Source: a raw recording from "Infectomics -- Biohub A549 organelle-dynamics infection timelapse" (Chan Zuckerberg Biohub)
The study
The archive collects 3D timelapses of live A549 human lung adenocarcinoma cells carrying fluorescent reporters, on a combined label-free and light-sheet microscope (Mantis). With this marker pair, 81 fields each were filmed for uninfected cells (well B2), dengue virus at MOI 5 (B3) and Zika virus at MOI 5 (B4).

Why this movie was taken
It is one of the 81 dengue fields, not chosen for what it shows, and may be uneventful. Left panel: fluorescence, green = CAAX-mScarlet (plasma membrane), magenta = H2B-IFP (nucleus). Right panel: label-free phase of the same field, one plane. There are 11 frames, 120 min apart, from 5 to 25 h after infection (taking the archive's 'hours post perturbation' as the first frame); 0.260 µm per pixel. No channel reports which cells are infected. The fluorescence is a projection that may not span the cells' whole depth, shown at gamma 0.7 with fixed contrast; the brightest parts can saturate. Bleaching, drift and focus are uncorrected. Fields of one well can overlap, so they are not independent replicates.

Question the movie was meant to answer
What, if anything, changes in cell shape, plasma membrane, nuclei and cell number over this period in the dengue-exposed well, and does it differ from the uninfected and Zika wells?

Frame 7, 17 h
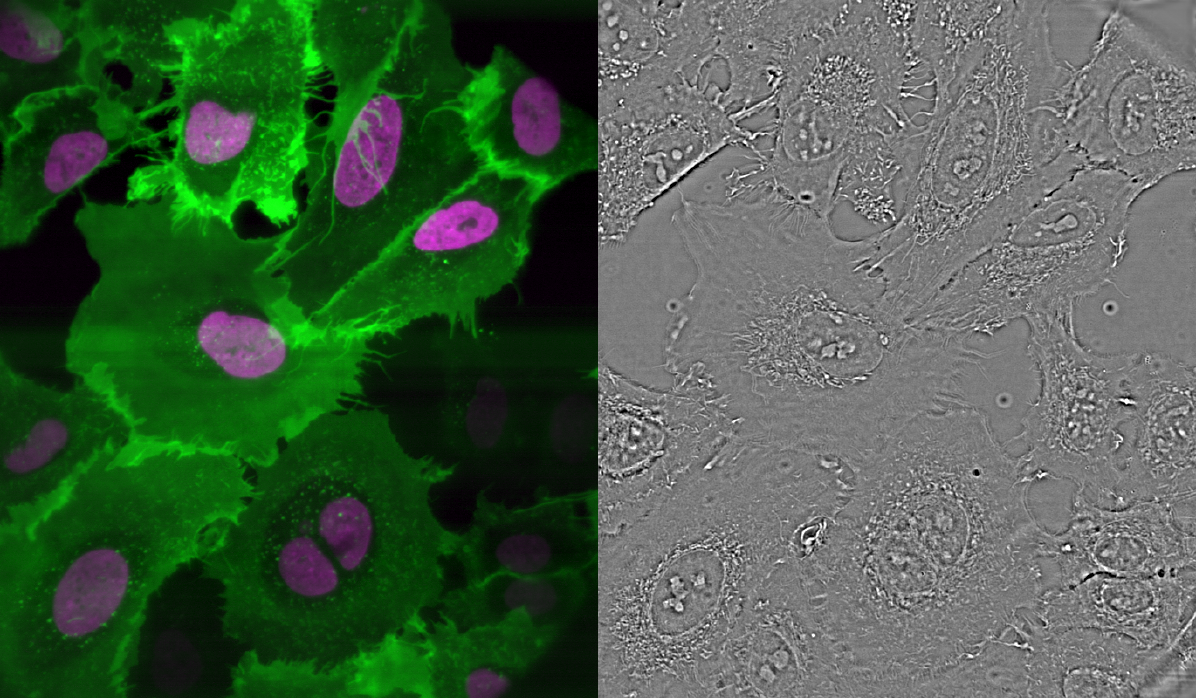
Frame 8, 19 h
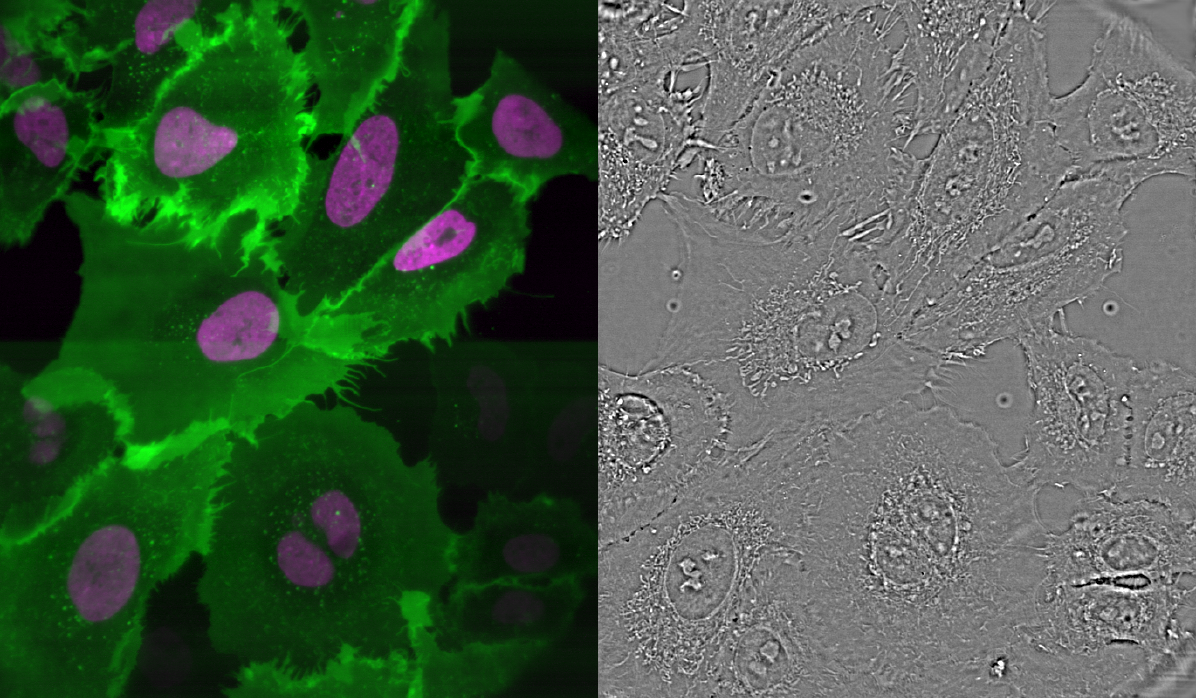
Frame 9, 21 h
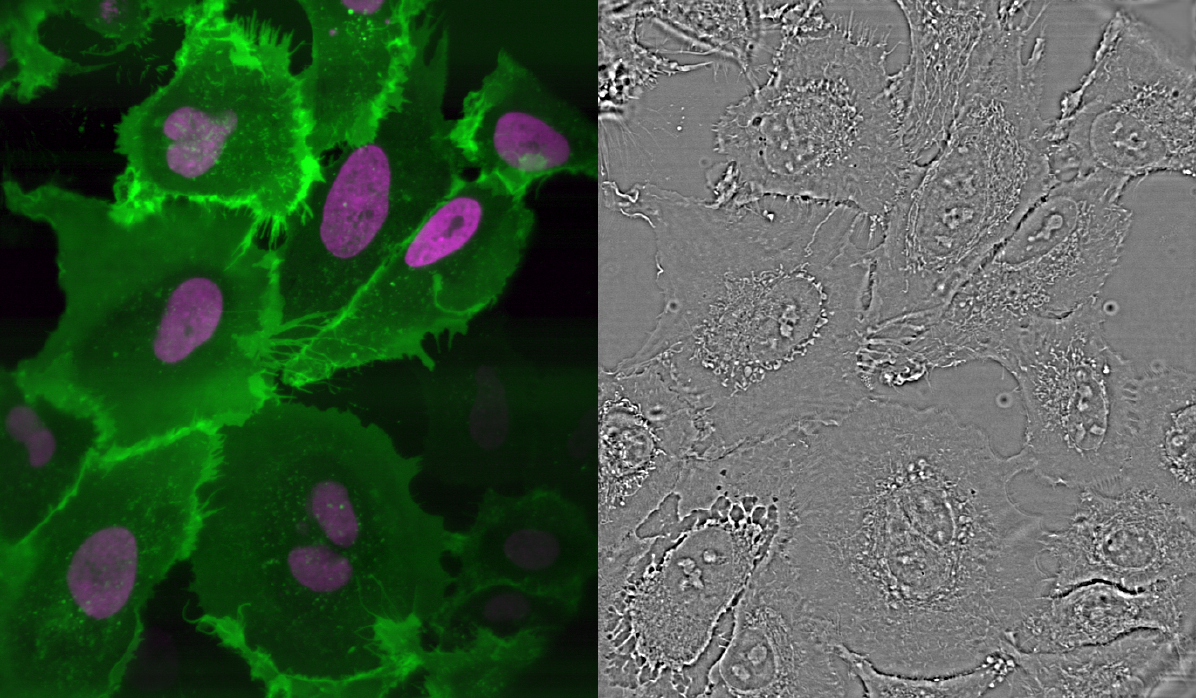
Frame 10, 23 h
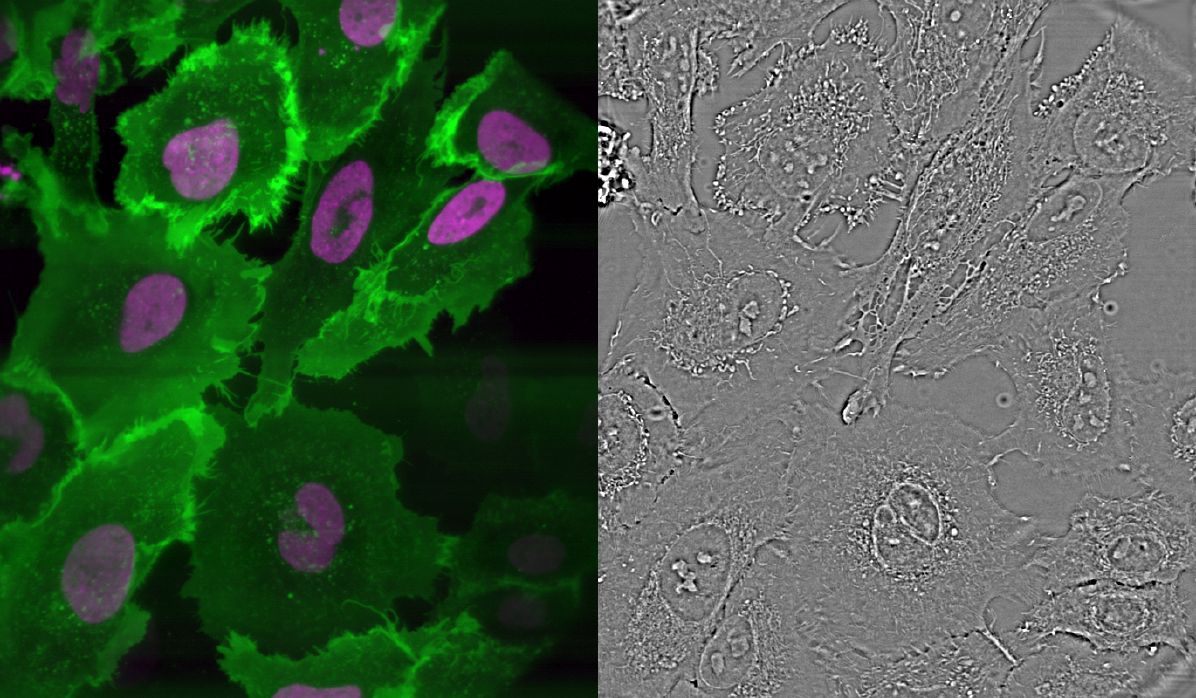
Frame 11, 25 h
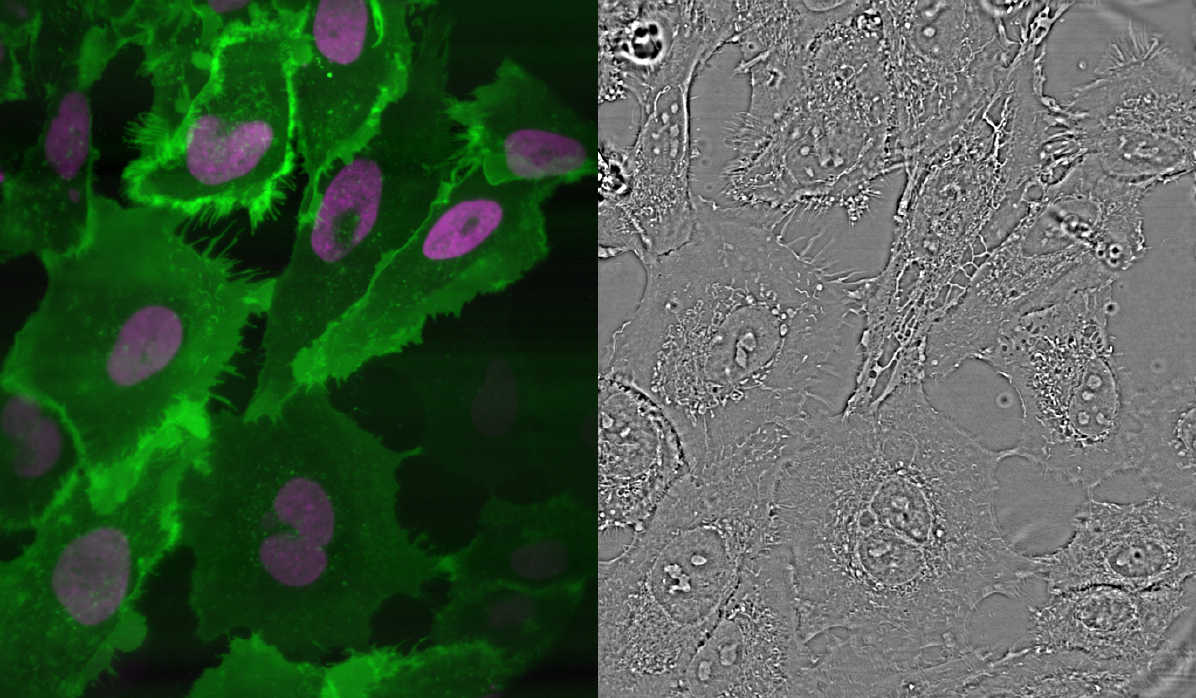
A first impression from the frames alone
An H2B-poor hole appears in an otherwise smooth nucleus and holds CAAX puncta by 25 h. The frames show a fairly evenly filled nucleus at 21 h, a dark patch inside it at 23 h, and a larger, lower patch with punctate CAAX signal over it at 25 h. The outer outline stays a single oval. The notes record only that H2B stays in one nucleus. The same cell becomes narrow and gains the branched phase network at these times. Inference: the nucleus may be dimpled from above or below by a membrane-rich organelle cluster, or a nucleolus may have enlarged. CAAX signal in the hole favours a dimple. A projection that misses part of the depth could also produce it.

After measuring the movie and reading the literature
A hollow forms in one nucleus
Between 21 and 25 hours in a dengue-exposed dish, the oval nucleus of one human lung cancer cell changed from evenly filled to having a large hollow under or over which small membrane dots gather, while its outer outline stayed oval; nothing shows that dengue caused it.

What could not be tested comes first. The geometry needs xz sections and the contents need organelle, lamin or viral markers; neither exists here. The claim rests on one cell in two frames.

The observation itself is real. An oval nucleus up and to the right of the central cell is evenly filled until 21 h, when only 2.2 µm² of its interior falls below 60% of the nuclear H2B median. At 23 h that area is 34 µm² and at 25 h 53 µm², with a floor of 14% and then 6% of the median. It holds at every threshold tried. The outline stays a smooth oval while projected area drops from 411 to about 340 µm². Bleaching, blur and illumination stripes would not carve a local hole in one sharp-edged nucleus.

A dimple, one of the first reader's two suggestions, is the best reading. At 23 h the hollow is a groove reaching the nuclear edge; at 25 h it is a pocket opening towards the lower edge. Membrane puncta are denser in it than in any random same-shape placement within the nucleus, at both times, and phase texture is coarser inside than outside it. Two measurements temper this: mean CAAX in the hole lies above the random mean but not above the random maximum, and phase texture rose across the whole nucleus.

The projection may have produced part of this. It may miss some depth, so a shallow concavity could look empty. The nucleus lost 42% of its summed H2B, but neighbours ranged from -33% to +31%, so that is weak evidence either way. A swollen nucleolus is unlikely: a large one next door makes a 10-12 µm² hole that keeps about 30% of the signal, and nucleolar-looking bodies persist beside the hollow.

No cause is shown. Compaction coincides in time and is only a guess. Nothing links the hollow to dengue: there is no infection marker, and one uninfected nucleus has a related, open, vesicle-filled indentation. None of 697 nucleus-frames in five other movies has a comparable enclosed hole, but the screen caught only one of the two known positive frames.

The archive has no paper. Cytoplasm-containing inpocketings of the nucleus are long known and frequent in tumour lines; doughnut-like nuclei occur in most lines screened. Flavivirus replication compartments of similar size are published, which keeps a viral reading open but unsupported. What is left as new is one timed live example of a known kind.

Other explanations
1. Limited-depth projection of a nucleus that lifted, tilted or became mildly concave, so that a shallow hollow looks empty. About 18% as main cause, and likely to exaggerate the depth even if a dimple is real.
For: the caption says the projection may not span the full depth; the target lost the most summed H2B (-42%); phase texture changed over the whole nucleus.
Against: neighbours vary widely (-33 to +31%), so -42% is weak evidence; edges stayed sharp; puncta concentrate in the hole; an empty patch in the middle of a sharp oval still needs some relief.

2. Enlarged or fused nucleolus. About 5%.
For: the site lies at or near the large nucleolus seen in phase at 19-21 h.
Against: the bright right neighbour's large nucleolus makes a 10-12 µm² hole with a floor near 0.3, not 53 µm² and 0.06; phase shows granules and not one smooth body; puncta are enriched; a nucleolar-looking body remains beside the hole. No nucleolar marker exists to test it.

3. Late-G2/prophase dimpling near the centrosome. About 4%; could be a subtype of the leading explanation.
For: large nucleus. Against: present in two frames 2 h apart with no condensation or rounding seen. Timing is general knowledge; the movie ends at 25 h.

4. True toroidal (through-hole) nucleus. About 3%.
For: H2B nearly absent. Against: it arose in interphase with a groove reaching the edge; published toroidal nuclei are presented as a chromosomal-instability marker.

5. Dengue replication membranes denting the nucleus: a possible content of the dimple, not another geometry. Untestable without viral or ER markers; about 7% that virus is causal.

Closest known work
NEAREST: PMC9243388 (opened by keyword passages), a review of nuclear folds, clefts and type II nucleoplasmic reticulum. Same: envelope inpocketing with a cytoplasmic core, found in many tumour lines; folds known on contraction since 1965; some viruses induce them. Differs: not A549 or dengue in the passages read. Left as new: only one live A549 example timed to within 2 h, without proof of the geometry.

PMC10822581 (passages): toroidal nuclei, doughnut shape with a void enclosing cytosolic components, detected in 80% of screened cell lines. Differs: a chromosomal-instability marker; here the void forms in an interphase nucleus and opens to the edge.

PMC10754076 (passages): Zika and dengue concentrate ER into perinuclear main replication compartments of 50-300 µm²; the time course, shown for Zika, rises from 16 h. Nuclear holes are not described in the passages read.

PMC8699624 (opened; keyword search returned no body text on nuclear deformation): abstract reports a toroidal Zika viroplasm with microtubules at the core.

PMC13288479 (passages; abstract): replication vesicles cluster on one side of the nucleus in West Nile and Zika infected A549 cells; no nuclear dent in the passages returned.

PMC10766649, PMC9376816, PMC7290758: not opened, abstracts only.

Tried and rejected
Convex-hull screen flagged halos, kidney-shaped and touching nuclei, including in uninfected and Zika movies; its counts were discarded. The local-threshold screen lost the target at 25 h, and its largest hits touched the edge or were merged nuclei; it also found dark areas above 10 µm² in every movie (2-4 nucleus-frames each, 7 in the main movie), so a dark interior patch alone is common and mostly nucleolar or edge-related. The enclosed-hole screen recovers 23 h but misses 25 h. In an earlier version I compared summed H2B with three neighbours only; two more (-33%, +31%) weaken that argument and are now included. H2B conservation cannot be judged because the projection type is unknown. Frames 1-2 of the target were not measured.

